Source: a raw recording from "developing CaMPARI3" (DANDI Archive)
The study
CaMPARI is a fluorescent calcium sensor that violet light converts permanently from green to red while calcium is high. It also dims reversibly when it binds calcium, the opposite sign to GCaMP. To develop CaMPARI3, the authors expressed CaMPARI1 and candidate variants in mice with viral vectors and compared them by two-photon imaging of living visual cortex.

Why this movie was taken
It is one of many recordings for that comparison. Living mouse phpV12-1 (P60, sex unknown) expresses CaMPARI1 variant 12 from a PHP.N-capsid virus injected retro-orbitally. Visual cortex, 70 µm deep by the recording's name, 950 nm excitation, during visual stimulation of unstored type and timing. Left: fluorescence, fixed contrast. Right: same area, fall below each pixel's 85th percentile in this clip, in units of estimated noise; dimming is white. The clip covers 59.6 s in 150 frames (0.4 s apart, 12 raw frames averaged each), with smoothing in time and space, more in space on the right. It is a 172 x 172 px crop of a 512 x 512 field; crop and excerpt were chosen using the authors' traces, so not random. No scale; no motion or bleaching correction. Faint mottle is noise; tissue movement, bleaching, stray light or vessel shadows can also show.

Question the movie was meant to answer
Does this variant's fluorescence change during visual stimulation, and if so where and when?

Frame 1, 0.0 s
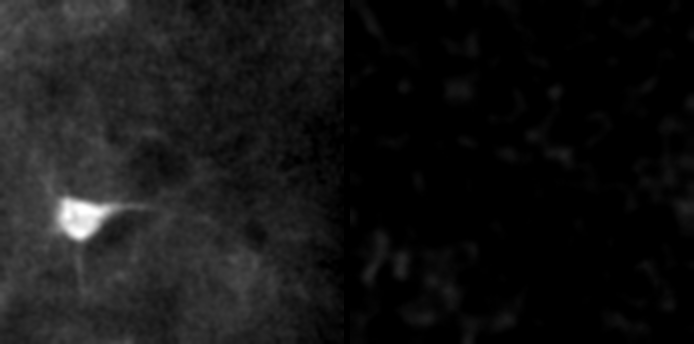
This is superficial visual cortex in a living mouse, where virus-infected neurons make a green CaMPARI1 variant. When such a neuron fires, voltage-gated channels admit calcium. The sensor's calmodulin binds it and grips its partner peptide, and the chromophore dims; as pumps and exchangers clear the calcium, brightness returns. Photoconversion needs violet light, which the background does not mention here, so the reversible dimming is the readout. The experiment asks whether visual input drives enough calcium entry for this variant to report it, and in which structures.

One neuron expresses strongly, its angular soma giving off a thick process to one side and finer ones above and below. At 70 µm it probably lies in layer 1, where most neurons are inhibitory, but shape and a nominal depth cannot settle its type. The surrounding haze is neuropil, fine dendrites and axons too thin to resolve; dark rounded gaps are probably unlabelled cell bodies or vessels.

The soma and most of the neuropil now sit near their own upper brightness, since the dimming map is almost empty apart from faint mottle at noise level. That fits low resting calcium, although tissue not yet bleached would also start bright.

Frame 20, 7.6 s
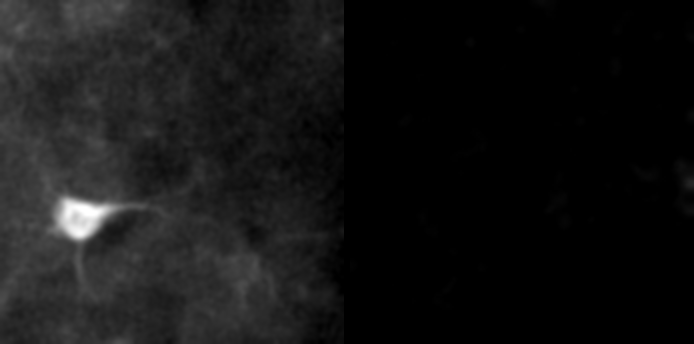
The neuron and surrounding neuropil show no calcium response that can be separated from tissue movement over these 7.6 s. The soma loses about 5% of its brightness between 1.6 and 3.6 s, but the neuropil beside it loses about 3% and distant tissue about 2% at the same time, and the soma's bright outline shrinks by several percent, as it would if the imaged plane moved. A weak, patchy dimming lingers in the neuropil around 4 s and fades over the next few seconds. A fainter patch lies over the soma and the base of its thick process at 6.0 to 6.4 s, when the neighbouring neuropil is already recovering, but it is gone by 7.6 s. Brief firing could dim the sensor this way, yet the fall is only 1 to 2% and not clearly more than the cell's usual fluctuation.

By 7.6 s the neurites stand out more sharply, and the thick process can be followed farther to where it seems to fork. The tissue has probably moved slightly in depth, bringing these fibres into focus, rather than the neuron growing or its calcium changing. The soma's centre looks a little dimmer than its rim, probably its nucleus, since CaMPARI sensors are usually built to stay out of it.

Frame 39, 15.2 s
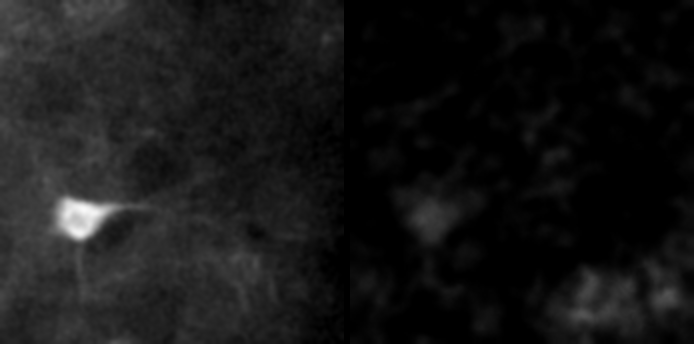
The neuron may be starting its first calcium rise of the clip. Until 14.0 s its soma stays near its upper brightness, but by 15.2 s the dimming map shows a faint patch over the cell body and the base of its thick process. The patch is centred on the soma rather than along one edge, which argues against simple sideways movement. Firing that opens calcium channels could do this, and 1.2 s is ample time for it.

A stronger patch appears at the same time in neuropil well away from the cell, among short bright neurite segments, with weaker specks elsewhere. Shared visual drive could load both soma and neuropil with calcium. A depth shift could also dim both, and the fine branches do fade in and out of focus over this interval, so this remains unsettled. Earlier neuropil patches, such as the one around 8.8 s, fade within a few seconds. Whether the soma's dimming lasts will help decide.

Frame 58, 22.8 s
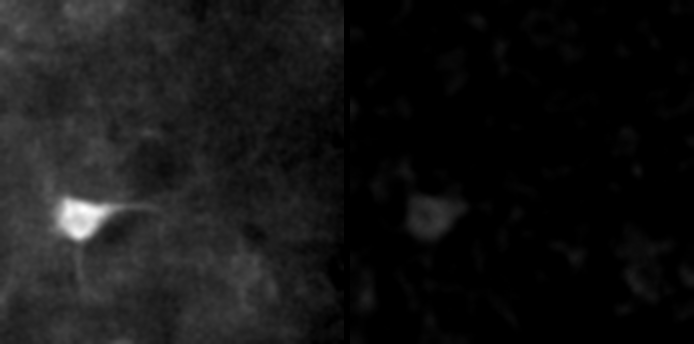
The neuron is beginning a new dimming about 8 s after the previous one, as renewed firing and calcium entry would produce. The somatic dimming at 15.2 s was more than a flicker: the cell stays about 4 to 5% below its brightness until about 17.6 s, with a brief partial rebound around 16.4 s, and then recovers over some 2 s. The neuropil beside it loses only about half as much. A few seconds of raised calcium followed by clearance would look like this, though so small a change could still come partly from movement.

The soma then stays near its upper brightness until 21.6 s. By 22.8 s it has lost about 5% again, matching the outline of the cell body and the base of its thick process, and slightly less at the centre. Calcium entering the cytosol around a sensor-poor nucleus would give this pattern. The surrounding neuropil is almost quiet, which argues against a depth shift of the whole field, though a bright cell is the most sensitive to small movements.

The distant neuropil patch lasts until at least 20.4 s, then largely recovers by 21.6 s. Sustained activity in local dendrites or axons could do this, but fine neurites there sharpen as it clears, so returning focus is at least as likely.

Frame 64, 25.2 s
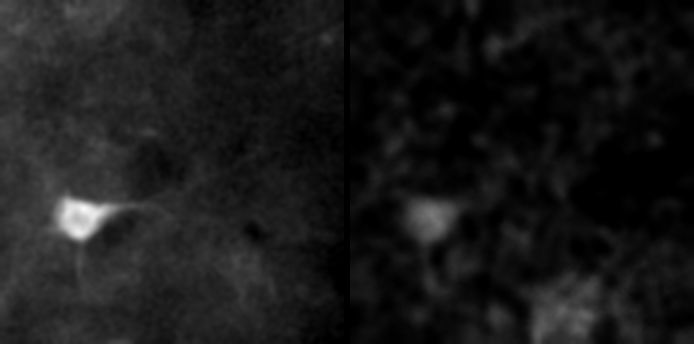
The neuron deepens the dimming that began around 22 s, and much of the neuropil now dims with it, as a shared volley of visual input would produce by loading axon terminals, dendrites and the soma with calcium together. The soma regains only a fraction of its loss at 23.6 s, then falls from 24.0 s to about 8% below its earlier brightness at 25.2 s, joined by its lower process. Over the same 1.2 s a patch of distant neuropil dims by about 4% and the rest of the field by 1 to 2%, so part of the fall is common to all the tissue.

Tissue movement remains a serious rival. The lower process grows fainter, but it belongs to the same neuron and carries the same dimming sensor, so calcium alone could make it fade. The better test lies outside the cell: the small dark gap in the distant neuropil becomes darker while its bright surroundings fade only slightly, which suggests a change of plane. Somatic dimming also now fills the centre instead of sparing it, which fits a new plane through the nucleus at least as well as a cytosolic calcium rise. Recovery while such outside landmarks stay still would favour calcium.

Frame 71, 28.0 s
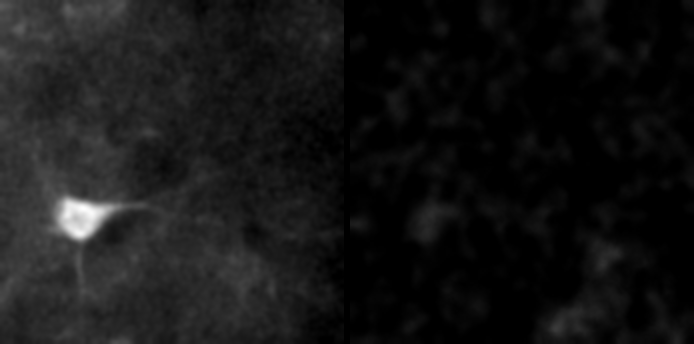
The neuron reaches its strongest dimming so far and recovers about halfway, as firing followed by calcium clearance would produce. The soma is lowest at 25.6 to 26.0 s, some 9% below its earlier brightness and nearly 4 s after the fall began, then brightens steadily, but at 28.0 s it is still about 4% down. Pumps and exchangers lowering calcium, and calcium leaving the sensor, could account for that return. The distant neuropil is lowest at the same time as the soma, within one frame, although it then begins to brighten slightly sooner. This gives no evidence that its inputs were active before the cell. The whole field also loses 2 to 3% at the trough, so only the rest of the somatic fall is the cell's own.

Recovery does not pass the test I set. Between 26.4 and 27.2 s, as the soma brightens, a small dark gap in the distant neuropil blurs again, so the tissue probably shifted in depth and back. The neuron's lower and upper processes reappear too, but falling calcium in them would do the same. A somatic calcium transient is plausible, but movement may have caused part of it.

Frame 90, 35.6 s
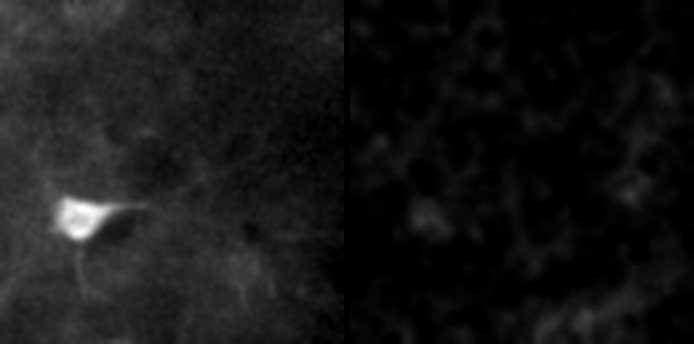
The neuron goes through a second strong dimming, the clearest so far, consistent with another burst of firing and calcium clearance. Its soma is back at its upper brightness by 29.2 s. It then falls quickly, losing about 8% between 29.6 and 30.8 s together with the base of the thick process, holds that level, and deepens to nearly 10% at 32.4 to 32.8 s. It recovers half of this within about 1 s and is nearly back at 34.8 s, with a weak renewed patch at 35.6 s. A fast fall, a plateau of 2 to 3 s and a return within about 2 s suit firing that is sustained and then stops.

The neuropil beside the cell loses only 2 to 3% and remote tissue about 1 to 2%, so the change is largely the cell's own. The small dark gap and the long straight fibre, which lie outside the cell, change little from before the fall to its deepest point, unlike in the first episode. Focus therefore explains this dimming less well. The lower process fades as the soma dims and later returns, as it should if calcium rises in it too. A local depth change at the soma is still not excluded.

Distant neuropil dims too, by about 3%, and stays down as the soma recovers.

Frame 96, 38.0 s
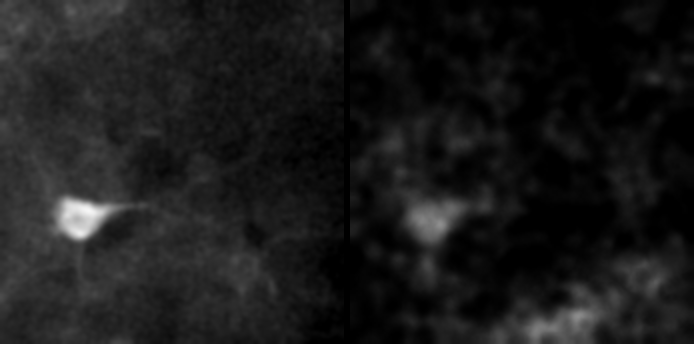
The neuron begins a third strong dimming, consistent with renewed firing and calcium entry. Its soma almost fully recovers from the second episode by 36.8 s, starts to dim at 37.2 s, and has lost about 7% by 38.0 s, joined by the base of the thick process and the lower process. The somatic falls began near 14, 22, 30 and 37 s, so they recur about every 8 s. In earlier CaMPARI recordings of mouse visual cortex, gratings drifted for 4 s and were followed by 4 or 8 s of gray [PMC9871923]; an 8 s cycle would therefore fit a repeating visual stimulus, but the timing was not stored here.

Distant neuropil never fully recovers from the previous episode and dims further from about 37.2 s, together with the soma.

Movement remains a rival, and a stimulus could also drive it on the same rhythm, as it could drive vessel dilation. The lower and upper processes fade as the soma dims, but they belong to this neuron, so their fading cannot separate calcium in them from loss of focus. The surrounding neuropil also loses 2 to 3%, so part of this fall is shared.

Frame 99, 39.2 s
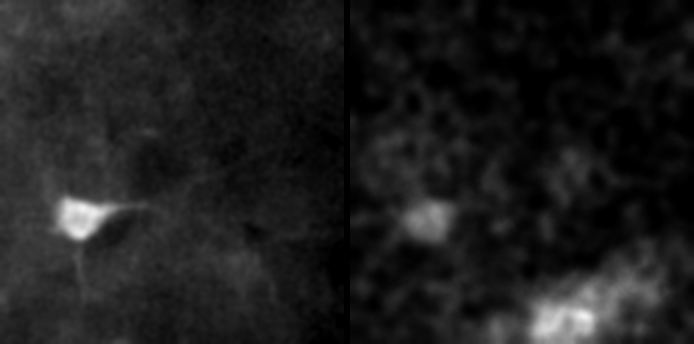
The neuron holds its third dimming rather than clearing it, as continued firing or slow calcium removal would produce. Its soma is lowest around 38.4 to 38.8 s and hardly brighter at 39.2 s, while the lower process regains part of its loss and the base of the thick process has only begun to. Thin neurites can clear calcium faster than a soma because they have more membrane for their volume, which could explain this order. Refocusing of the lower process could do so as well, but somatic dimming that persists while that process is clearer weakens the idea that both simply leave focus together.

Distant neuropil keeps dimming and spreading, overtaking the soma as the strongest signal by 39.2 s, when it has lost about 7% since 36.8 s. Sustained activity in many local axons and dendrites could do this. However, its fine neurites fade into haze over the same interval, so tissue moving in depth, perhaps with some tilt, probably contributes there.

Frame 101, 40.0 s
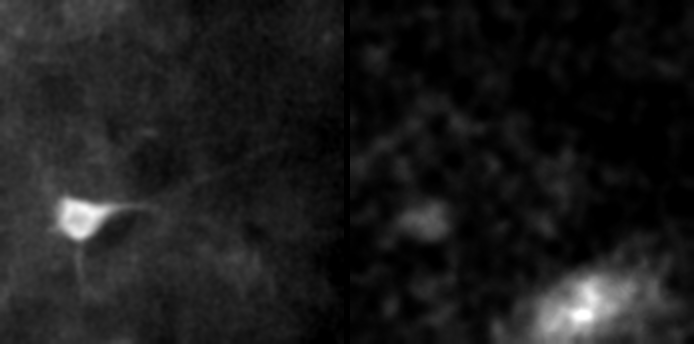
The neuron is clearing its third dimming while the distant neuropil stays dimmed and deepens slightly, so the two are now changing in opposite directions. The soma brightens steadily from 39.2 to 40.0 s, regaining more than a third of what it lost, as expected if firing has slowed and pumps and exchangers are lowering calcium. The pace is similar to the end of the second episode, which recovered by half in about 1 s.

The neuropil patch grows more intense and compact, but its strongest part stays in the same place. That suits the same axons and dendrites remaining active, or a lasting local loss of light, better than activity passing from one group of neurites to another. A shifting focal plane is also likely: the local neurites and small dark gap blur, while a long, straight fibre beyond the thick process becomes clearer. A uniform brightness loss cannot explain these opposite trends, though tilted or uneven tissue movement still could.

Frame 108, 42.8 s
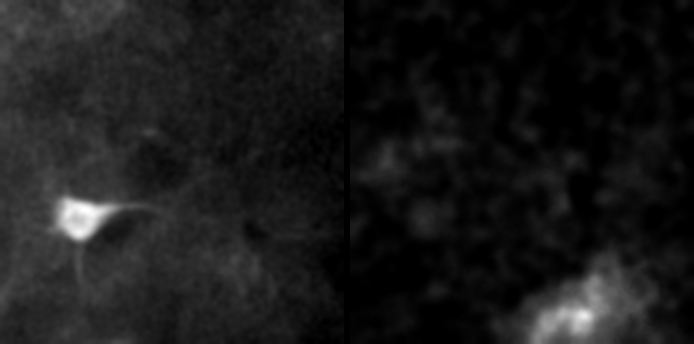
The neuron finishes clearing its third dimming, as expected when firing stops and pumps and exchangers return calcium to rest. By 40.8 s, about 2 s after the trough, its soma is within about 2% of its brightness before the episode, and over the last 0.8 s of that return its lower process hardly changes in clarity, so refocusing explains this part poorly. A faint somatic patch around 41.6 to 42.0 s is a fall of under 2%, and the neuropil beside the cell and remote tissue fall by as much, so it is not a separate calcium event.

The distant neuropil recovers much more slowly. Its patch weakens but is still strong at 42.8 s, more than 5 s after it began to deepen. The small dark gap nearby has sharpened again and the long straight fibre has faded, yet the dimming persists, which weakens my suggestion that a depth shift explains it. Prolonged activity in local axons and dendrites could sustain it, but so could lasting tissue displacement or a dilating vessel above that absorbs more light. In mouse visual cortex even calcium-insensitive GFP changes brightness when vessels dilate [PMC12119086].

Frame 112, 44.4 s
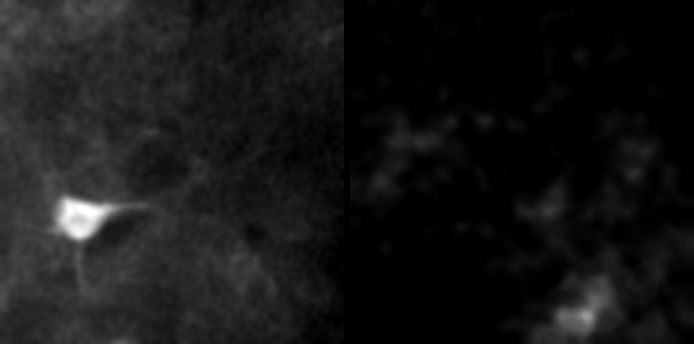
The distant neuropil is slowly returning toward its upper brightness, as it would if local axons and dendrites were falling quiet and pumps were clearing their calcium. Its dimmed patch weakens steadily from 43.2 s and contracts, its flank farthest from the cell recovering first, until a small moderate core remains at 44.4 s, over 7 s after it began to deepen. Meanwhile the neuron is at rest: a trace of dimming over its soma at 42.8 to 43.2 s is gone by 43.6 s, so the two recover on quite different schedules.

Movement regains weight as an explanation. As the patch shrinks, its fine neurites, the lower process and the branches beyond the thick process all become clearer, so the tissue is probably drifting back into its earlier plane. A slowly narrowing vessel above could also fit. Weak patches above the soma and beside the small dark gap are too faint to call calcium responses.

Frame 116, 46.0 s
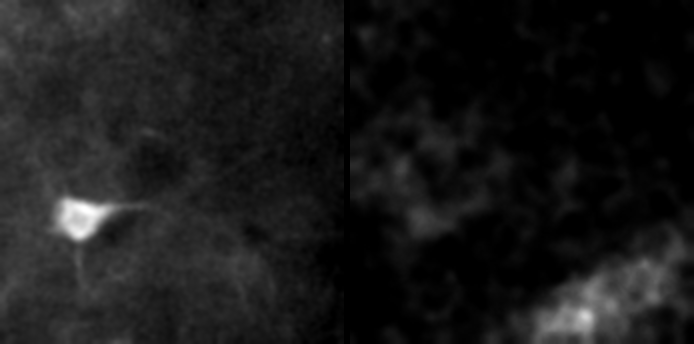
The distant neuropil dims again before it has fully recovered, as renewed activity in local axons and dendrites would produce. Its small core holds through 44.8 s. From 45.2 s dimming spreads away from the cell, and by 46.0 s it forms a broad band, so the return I described at 44.4 s was interrupted rather than completed. The neuron joins in weakly: its soma falls by nearly 5% between 44.8 and 46.0 s, while the neuropil beside it falls by about 2%. The onset is about 8 s after the third strong episode began, in step with the spacing of the earlier falls. A cycle in which this cell fires less would give a smaller dip, as would slight movement or light loss on the same rhythm, since weak dimming also appears in the neuropil above.

Movement probably contributes to the band. As it spreads, the lower process fades, the small dark gap blurs and the long straight fibre reappears, the same change of plane seen around 40.0 s. A band could also be the shadow of a dilating vessel above, but no vessel is visible here to confirm that.

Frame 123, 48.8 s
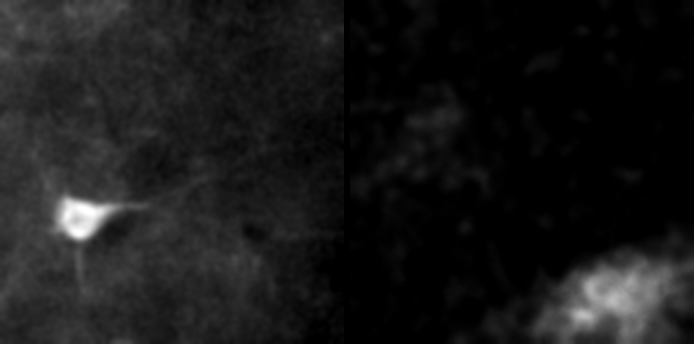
The neuron recovers from its weak dip while the distant neuropil remains dimmed, so whatever sustains the neuropil signal is not holding the soma down. The soma starts to brighten after 46.0 s, is still about 3% down at 46.8 s and is back within 1% of its earlier brightness by 48.8 s. The fourth event I raised as possible therefore stayed small and brief: half the depth of the strong ones, though about twice that of the neuropil beside it. Weak dimming above the cell also subsides to little more than mottle.

The neuropil band holds its strength, but between 47.2 and 48.8 s its strongest part spreads inward from the far edge of the view and the band becomes a rounded mass. Calcium entering a changing set of local axons and dendrites could do this without firing in this cell. A local change of plane is probably a better explanation for the shift: short bright neurites there fade into haze as the dimming moves over them, while the dark gap and the fibre beyond the thick process become clearer. A vessel's shadow could still sustain the band.

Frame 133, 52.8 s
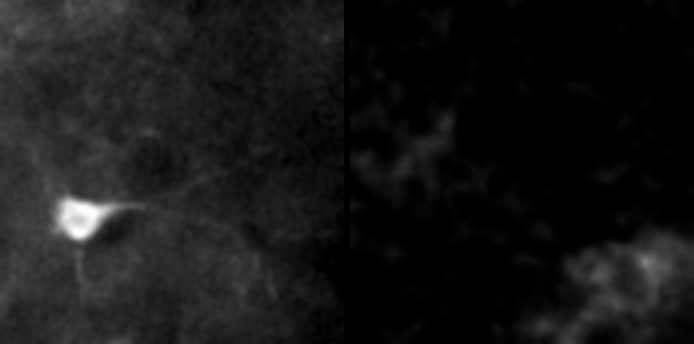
The neuron stays near its upper brightness while the distant neuropil slowly recovers, as expected if axons and dendrites there are falling quiet and clearing calcium without this cell firing. The neuropil dimming is strongest around 49.6 to 50.0 s, then weakens to about 52.0 s, leaving a patchy remnant at 52.8 s. The soma is at its brightest for many seconds around 51.2 to 52.0 s, about 8 s after its previous bright spell near 44.4 s, so the rhythm of about 8 s continues in weaker form. If it comes from repeated stimuli, smaller dips could mean that the cell prefers some of them, but nothing here identifies which were shown.

Refocusing probably explains part of the neuropil's recovery. By 52.8 s the small dark gap has blurred while short neurites reappear beside a hollow in the dimmed patch, and the thick process can again be followed along its curve.

Neuropil above the cell dims weakly around 49.6 to 50.0 s and keeps a faint trace, so the subsidence I described at 48.8 s did not last. Calcium or tissue drift could cause this.

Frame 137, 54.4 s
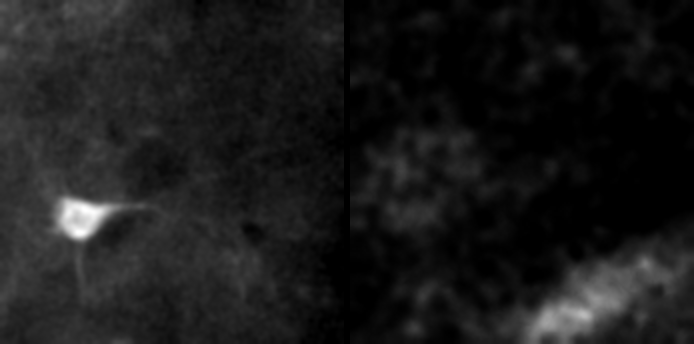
The distant neuropil dims again before recovering, as renewed calcium entry into local axons and dendrites would produce. The remnant changes little until 53.2 s. Then its hollow fills, and by 54.4 s the patch has become a compact diagonal band whose strongest part lies nearer the bottom edge of the view, while its former brightest spot changes much less. Different neurites becoming active in turn could shift it this way.

A change of plane is at least as likely: over the same 1.2 s the thick process's far branches and the short neurites fade while the small dark gap sharpens. The band's straight, well-defined near edge would also suit the shadow of an overlying vessel, though none is visible.

The neuron dims again too, about 8 s after its last weak dip. Its soma loses 3 to 4% between 52.8 and 54.4 s while the neuropil beside it loses about 1%. A small calcium rise could do this, but weak dimming also spreads through the tissue above, remote tissue falls by 2%, and the soma's bright outline shrinks slightly, so a depth shift may account for much of it.

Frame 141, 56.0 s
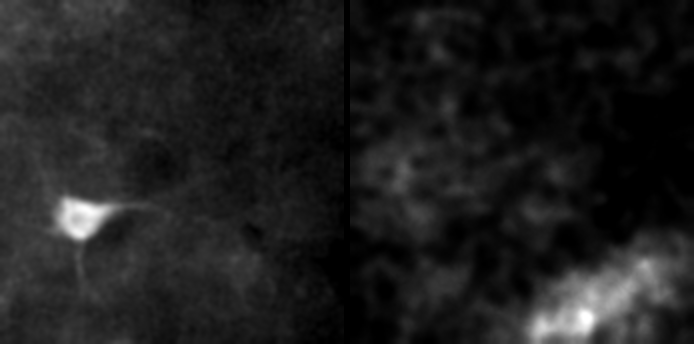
The distant neuropil keeps deepening its dimming in place, as it would if the same local axons and dendrites stayed active and calcium entered faster than pumps could clear it. The band gains strength gradually from 54.4 to 56.0 s, especially near the bottom edge of the view, while its flank toward the cell stays largely fixed. That steadiness argues against a travelling wave of activity and suits either sustained calcium or an overlying vessel's shadow.

Refocusing explains this less simply than I suggested at 54.4 s: the thick process's far branches, which had faded as the band formed, reappear by 55.2 s, yet the dimming still grows. Short neurites beside the band do blur by 56.0 s, so uneven tissue movement remains possible.

The neuron stays 4 to 5% below its upper brightness without deepening, while the neuropil around it keeps falling and has nearly caught up. The somatic fall is therefore now mostly shared with its surroundings, which points to movement or lost light more than to firing in this cell.

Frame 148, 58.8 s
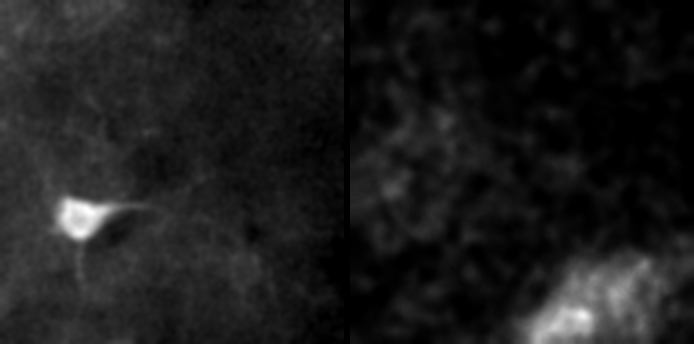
The distant neuropil reaches its deepest dimming of the clip and then begins a slow, partial recovery, as it would if calcium clearance were starting to exceed entry in its axons and dendrites. The band is strongest around 57.2 to 58.0 s, when this tissue is some 12% below its early brightness, then weakens by 58.8 s, though its core at the bottom edge remains strongly dimmed. Its end farthest from the cell retreats and its near edge becomes less straight, so a fixed vessel shadow fits less well than I suggested at 56.0 s. Uneven tissue movement still fits: the thick process's far branches sharpen around 57.6 to 58.4 s, then fade.

Weak spots beyond the thick process strengthen around 56.4 to 56.8 s and are nearly gone by 58.8 s, too faint to call activity.

The neuron stays about 5% down until 58.4 s and only then starts to brighten. The neuropil beside it is almost as far down and rises with it, so this long dip is a poor candidate for firing. The three strong episodes between about 22 and 41 s, and the second above all, remain the clip's best candidates for somatic calcium responses. Their spacing of about 8 s suits repeated stimulation, but without stimulus timing or motion correction none can be tied to vision.

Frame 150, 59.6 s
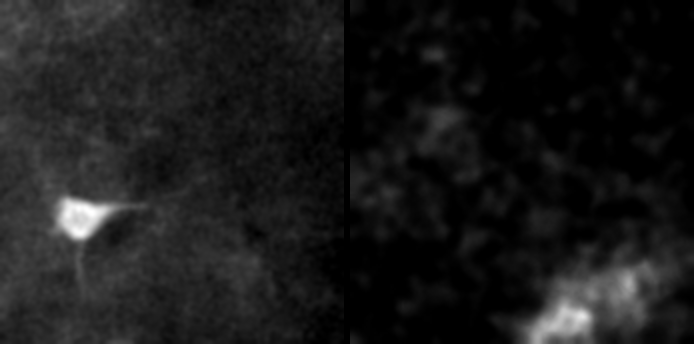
The distant neuropil keeps recovering slowly, as it would if calcium clearance were outpacing entry in some of its axons and dendrites but not others. Over these 0.8 s the outer part of the band dims less and breaks up, while the core at the bottom edge of the view stays strongly dimmed, so the clip ends before recovery is complete. Uneven movement remains possible: short neurites beside the band and the fine branches above the cell blur by 59.6 s, though that last frame is also grainier.

The neuron brightens together with the tissue around it and ends 2 to 3% below its recent upper brightness, so its sensor is probably close to its low-calcium state.

The variant's fluorescence therefore does change here: in three strong somatic episodes between about 22 and 41 s, in weaker somatic dips on nearly the same 8 s spacing, and in longer neuropil episodes. Calcium is most convincing for the second strong somatic episode, in which the surrounding tissue changes least. Movement and light loss are not excluded elsewhere, and the link to vision is untested.

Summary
Neurons in superficial visual cortex here carry a calmodulin-based sensor that dims as firing lets calcium in and brightens as pumps and exchangers remove it. One strongly expressing neuron, possibly in layer 1, dims repeatedly, about every 8 s. After an early fall shared with the whole field near 3.6 s, its soma loses about 5% from 14.0 s and stays down until about 17.6 s. Three strong episodes follow: a fall from 22.0 s to 9% at 25.6 to 26.0 s, a fast fall from 30.0 s to nearly 10% at 32.8 s, and a fall from 37.2 s to about 7% at 38.4 to 38.8 s. Weaker dips of about 5% follow at 46.0 s and from 53.6 to 58.8 s. The neuropil beside it falls less each time, but in the last dip nearly as much. Distant neuropil dims with the soma at 25.6 s, then deepens from 37.2 s. It is strongly dimmed at 40.0 s, recovers in part by 44.4 s and 52.4 s, is deepest around 57.2 s, and is recovering only partly at 59.6 s. Outside landmarks change focus in some of these episodes, so tissue movement accompanies many changes.

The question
The movie answers partly. Fluorescence does change: the soma dims in three strong episodes, best seen at 26.0, 32.0 to 33.2 and 38.4 to 38.8 s. The second is the best calcium candidate: dimming follows the soma, falls within about 1 s and clears within about 2 s, while neighbouring neuropil loses only 2 to 3% and outside landmarks stay nearly unchanged. During the first, a small dark gap and a fibre outside the cell change as if the plane had shifted. Distant neuropil changes as much and for longer, at 40.0, 52.8 and 59.6 s, but refocusing or vessel absorption could produce much of this; in mouse cortex even calcium-insensitive GFP varies as vessels dilate [PMC12119086]. Spacing of about 8 s would match the 4 s gratings followed by 4 s of gray used in some earlier CaMPARI recordings [PMC9871923], but without stimulus timing or motion correction neither change can be tied to vision. One responsive-looking cell in a chosen crop cannot rank the variant.

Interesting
1. Somatic dips recur about every 8 s with unequal depth: about 5, 9, 10, 7, 5 and 5%. A cell tuned to some stimuli but not others would respond unevenly to a regular series. Confidence in the rhythm is moderate, with only six cycles, and in its cause low, since movement, vessels and stray light can follow a stimulus too. Averaging the full recording on stimulus times, by stimulus type, would test it.

2. Neuropil dimming outlasts the soma's. At 52.8 s the neuropil is dimmed but the soma is not. Local axons and dendrites might be active without recruiting this cell. Confidence is low, since uneven movement or a dilating vessel could do it. A calcium-insensitive fluorophore of another colour, with vessels labelled, would separate these.

3. The neuron's own processes fade as its soma dims and return as it recovers. Because they carry the same dimming sensor, this could be calcium entering dendrites rather than lost focus. Confidence is low, because the processes are thin and easily leave the plane. Rapid imaging of several planes, with a second, calcium-insensitive label, would decide.

